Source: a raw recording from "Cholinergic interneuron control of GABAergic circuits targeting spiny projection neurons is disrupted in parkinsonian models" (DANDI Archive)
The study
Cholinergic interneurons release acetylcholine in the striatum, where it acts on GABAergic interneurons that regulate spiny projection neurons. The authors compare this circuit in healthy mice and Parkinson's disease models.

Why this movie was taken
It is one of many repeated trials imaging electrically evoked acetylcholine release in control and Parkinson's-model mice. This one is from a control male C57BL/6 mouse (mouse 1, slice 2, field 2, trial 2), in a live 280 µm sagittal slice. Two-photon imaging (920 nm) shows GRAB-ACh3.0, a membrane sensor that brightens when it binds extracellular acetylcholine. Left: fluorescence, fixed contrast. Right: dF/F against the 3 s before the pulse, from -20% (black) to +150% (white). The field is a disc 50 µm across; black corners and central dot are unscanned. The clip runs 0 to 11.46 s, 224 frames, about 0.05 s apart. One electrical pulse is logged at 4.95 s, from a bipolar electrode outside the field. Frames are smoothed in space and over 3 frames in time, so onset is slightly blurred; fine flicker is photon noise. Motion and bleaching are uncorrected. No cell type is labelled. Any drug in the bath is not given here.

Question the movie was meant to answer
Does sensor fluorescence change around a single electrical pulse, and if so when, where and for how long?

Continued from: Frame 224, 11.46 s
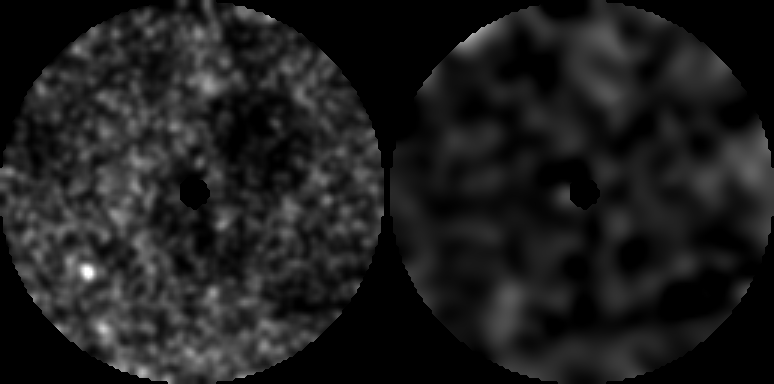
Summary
Striatal cholinergic interneurons release acetylcholine from dense axons, acetylcholinesterase hydrolyses it, and GRAB-ACh3.0 reports what reaches the surrounding membranes. From 0 to 4.78 s no coherent rise occurred; the sensor faded by about 5% over the first 1.5 s, probably from scanning, and tonic release could be hidden in the baseline. At 4.93 s, the frame during which the pulse probably fell, acetylcholine began rising across the field. Mean dF/F peaked at about 57% at 5.04 s, so many axons were probably recruited together. The centre led the rim by a fraction of a frame, as in other trials, which probably reflects scan order rather than a travelling front. The signal then fell everywhere, to about 24% at 5.29 s and 15% at 5.40 s, and a slower tail ended near 6 s. Enzymatic breakdown and diffusion probably cleared the transmitter, while sensor unbinding stretched the decay. No second field-wide rise followed through 11.46 s. Sensor-poor regions, probably cell bodies, responded weakly and stayed within about 0.3 µm of their places, so the same tissue remained in view.

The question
Yes: sensor fluorescence rose around the single pulse. The movie answers when and for how long clearly in outline, and where only partly. The signal was flat at 4.78 s, rising at 4.93 and 4.98 s, highest at 5.04 s, about a quarter of peak at 5.40 s, about 8% dF/F at 5.70 s and near baseline by about 6.0-6.2 s. Smoothing and scan time blur the onset by about a frame. The rise filled the neuropil, was strongest near one edge and weakest in sensor-poor regions. Individual release sites cannot be resolved. This control trial alone cannot show reliability or a disease difference.

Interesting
1. Neuropil near one edge reached about 107% dF/F, nearly twice the field average, and was still at least double it from 5.40 to 5.55 s. Its resting brightness was only slightly above average, and the small tissue shift does not explain the difference. Release sites could be denser there, clearance slower or background fluorescence lower. Confidence is high for the difference in this trial and low for its cause. Averaging repeated trials, applying saturating acetylcholine and staining for cholinergic varicosities would test this.

2. The signal halved within about 0.2 s of its peak, with a time constant near 0.27 s. Reported slice values for this sensor's decay after electrical stimulation are longer, at 0.9-3.7 s [PMC9363114], so those values probably include transmitter persistence as well as unbinding. Acetylcholinesterase therefore probably remains active, and the true transient may be shorter. Confidence is high for the fall and moderate for the cause. A drug that inhibits the enzyme prolonged such signals in other striatal slices [PMC13449880]; repeating that here, and measuring the sensor's lag with brief acetylcholine puffs, would test it.

3. Neither a distinct field-wide dip nor a rebound followed for 6.5 s; a 2-3% decline by the end fits slow bleaching. Local interneurons may not have paused and rebounded together, or tonic release may be too small to detect. Confidence is moderate that no large rebound occurred, but low about firing. Cell-attached recording, with a muscarinic antagonist that blocks the sensor to reveal baseline tone, would help.

